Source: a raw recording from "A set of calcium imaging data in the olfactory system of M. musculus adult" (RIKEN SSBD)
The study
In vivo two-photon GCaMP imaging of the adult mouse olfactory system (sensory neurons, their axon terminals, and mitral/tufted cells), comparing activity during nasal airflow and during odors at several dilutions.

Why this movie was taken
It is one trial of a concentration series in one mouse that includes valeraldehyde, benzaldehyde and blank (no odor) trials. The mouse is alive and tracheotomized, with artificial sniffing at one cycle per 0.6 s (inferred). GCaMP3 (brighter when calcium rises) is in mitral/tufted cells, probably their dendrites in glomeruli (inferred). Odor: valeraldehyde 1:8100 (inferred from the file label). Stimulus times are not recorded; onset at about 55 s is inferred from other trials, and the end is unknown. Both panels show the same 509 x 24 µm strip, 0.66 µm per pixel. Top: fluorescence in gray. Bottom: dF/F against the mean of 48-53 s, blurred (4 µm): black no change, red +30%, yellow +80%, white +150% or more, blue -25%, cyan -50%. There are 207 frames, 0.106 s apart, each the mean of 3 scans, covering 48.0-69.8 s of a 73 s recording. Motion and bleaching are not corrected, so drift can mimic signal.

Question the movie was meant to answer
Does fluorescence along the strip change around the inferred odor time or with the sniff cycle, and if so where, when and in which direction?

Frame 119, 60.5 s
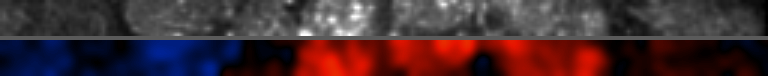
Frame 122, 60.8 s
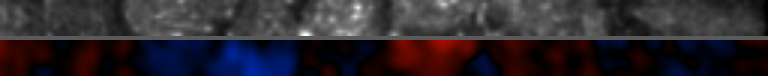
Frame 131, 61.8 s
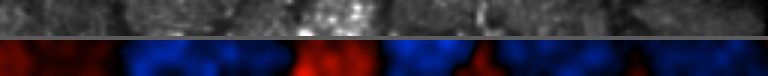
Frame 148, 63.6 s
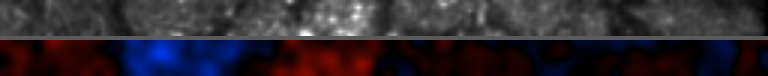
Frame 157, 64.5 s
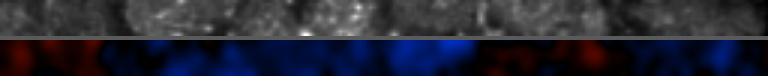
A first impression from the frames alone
After odor, depressed mean and airflow rhythm in odor-recruited glomeruli but not in the central glomerulus. The strongest responder sits about 10-12% below baseline from 61.3 to 61.8 s. The large glomerulus stays about 8-14% low with its sniff rhythm cut to less than half, and recovers its peaks only near 66 s. Over the same sniffs the unrecruited central glomerulus keeps swinging well above baseline. From other work, airflow sensitivity of olfactory sensory neurons depends on the same cAMP cascade as odor detection. Odor-adapted receptors could therefore also lose airflow drive, lowering both mean and rhythm only where odor had acted (inference). Outlasting GABAergic inhibition is the alternative. The longest deficit is in the large glomerulus, whose odor response faded first, which response size alone would not predict.

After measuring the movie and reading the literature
Many odor-excited glomeruli pulse less afterwards
In one mouse, most of the olfactory bulb spots that an odor strongly excited afterwards pulsed more weakly with each sniff and usually also dimmed, for about a second up to the end of the recording, while most spots it barely excited kept pulsing; the cause, in the nose or in the brain, was not tested.

A glomerulus here pulses with each artificial sniff even in clean air. Does an odor leave the glomeruli it excited less able to do so? The cause could not be tested: there are no sensory-axon recordings under this protocol, no blockers, no calcium-insensitive channel, no repeats and one mouse.

The observation stands. In the valeraldehyde trial the large glomerulus B, the strongest responder E and its neighbour F sink to -17, -17 and -9% after the response ends near 61 s, and their sniff amplitude falls from 9.8, 7.6 and 8.5 to 3.3, 3.2 and 1.9, below every pre-odor window. E and F are weakest for about three sniffs; B recovers near 66 s. The central glomerulus D keeps its rhythm. Its raised mean, however, also occurs in the blank. The blank also lowers G's rhythm, so G is set aside, and E's slightly (6.5 against a minimum of 7.0). Drift and bleaching do not explain B, E and F falling while A rises, and averaging treats all epochs alike.

Across the four odor trials, rhythm was low afterwards in 11 of 13 excited glomerulus-trials and 3 of 11 unexcited ones; low rhythm with a mean below baseline occurred in 10 of 13 and 0 of 11 (cut-off chosen after seeing the data). Without G these are 10 of 12 against 3 of 8, and 9 of 12 against 0 of 8. Benzaldehyde repeats the loss in E and F in 3 of 3 trials.

Several results limit this. B, excited by benzaldehyde at 1:100 and 1:900, kept its rhythm. A lost rhythm at 1:300 and 1:900 without being excited. When trials are shuffled within each glomerulus, odor peak no longer predicts rhythm loss significantly (p 0.15), only mean (p 0.03), so fixed differences between glomeruli may contribute. The first reader's argument that the earliest-fading response leaves the longest deficit holds for B in this movie but not across 12 glomerulus-trials (Spearman -0.04).

Mean and rhythm tend to fall together, as if the airflow-driven part of resting calcium were lost (inference). D, depressed during benzaldehyde, is back near baseline within one or two seconds of offset, which argues against long-lasting lateral inhibition as the main cause. Receptor adaptation, inhibition within the glomerulus and after-hyperpolarization all remain. B, late in odor, is low but still pulsing, and pulses less when odor leaves, which mildly fits lost airflow drive.

The nearest opened paper, PMC4585128, places habituation of M/T glomeruli to odor in the periphery; what is left as new is the loss of clean-air rhythm within seconds. The likely source, Iwata et al. 2017, could not be opened and probably plots these traces.

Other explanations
1. Lateral inhibition outlasting odor: about 15% as main cause. For: D during the benzaldehyde trials and A at 1:900 are depressed during odor; A's rhythm stays low after 1:300 and 1:900 though its mean does not. Against: D's mean and rhythm are back at or near baseline within 1-2 s of the inferred 61 s offset in all 3 benzaldehyde trials, and A and D are not depressed in the main movie.
2. Intraglomerular or presynaptic inhibition, or after-hyperpolarization of the same M/T cells: about 40%. Same spatial pattern; nothing here excludes it.
3. Valve-linked airflow change: about 8%. For: the blank shifts D, F and G near 55 and 61 s, and lowers rhythm in G and slightly in E. Against: B and F do not lose rhythm in the blank, and A rises as B, E and F fall.
4. Stable differences between glomeruli (E and F prone to loss, D resistant): not excluded for rhythm (within-glomerulus p 0.15). Against it as the whole story: B loses rhythm after valeraldehyde but not after benzaldehyde.
5. Bleaching, drift, focus, averaging: below 5% in the main movie. Three-scan averaging leaves about 5.7 frames per sniff, in every epoch alike; ROI means do not depend on the 4 um dF/F blur. Neighbour bleed could mix edges, but both halves of B and E fall.
6. GCaMP3 floor: can explain why mean and amplitude fall together, not why they fall.
7. Lingering odor with inhibition: about 10%. B late in odor is at -12% with a 15% peak-to-peak rhythm that shrinks to 5-9% after offset, the opposite of relief.

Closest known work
NEAREST OPENED: PMC4585128 (passages). M/T GCaMP2 responses to odor fall to about 70% one minute after 30 s of odor while olfactory-nerve stimulation still works, placing habituation peripherally. Same: odor-exposed glomeruli lose later drive. Left as new: the lost drive here is the clean-air sniff rhythm, seconds after an odor response, per glomerulus, with the mean dropping too.
PMC11908152 (passages): sensitive M/T glomeruli can respond less at high concentration, explained by intra- and interglomerular inhibition; nothing on post-odor airflow rhythm in the passages read.
PMC13116878 (passages): resting glomerular calcium partly depends on airflow-driven sensory firing; cites Iwata.
PMC7378796 (passages): sniff-locking of sensory and M/T GCaMP signals; no post-odor loss in the passages read.
PMC6597857 (passages): artificial inhalation; notes incomplete odor clearance just after odor, a caveat here.
Iwata et al. 2017 and primary work on odorant-receptor mechanosensitivity: not opened.

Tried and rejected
Early collapse predicts longest deficit: true for B within the main movie (66.5 s against 63.1 and 62.5 s for E and F), fails across 12 glomerulus-trials (Spearman -0.04); I withdraw it as a rule. Late-odor level as predictor: no relation. Within-glomerulus dependence of rhythm on odor peak: p 0.15, not established. G as evidence: dips in the blank. D's raised mean as odor effect: also in the blank. Global bleaching, drift, duplicates: rejected. Phase shift instead of amplitude loss: B's phase at 61.8 s (-16 deg) is within its pre-odor range (-13 to -26). In 1.85 s windows with only a constant and slope, E's loss (min ratio 0.56) did not exceed its blank minimum (0.52); detrended windows and cycle peak-to-peak put it below its pre-odor windows. Prior reports of post-odor loss of clean-air rhythm: none found, in a limited search.

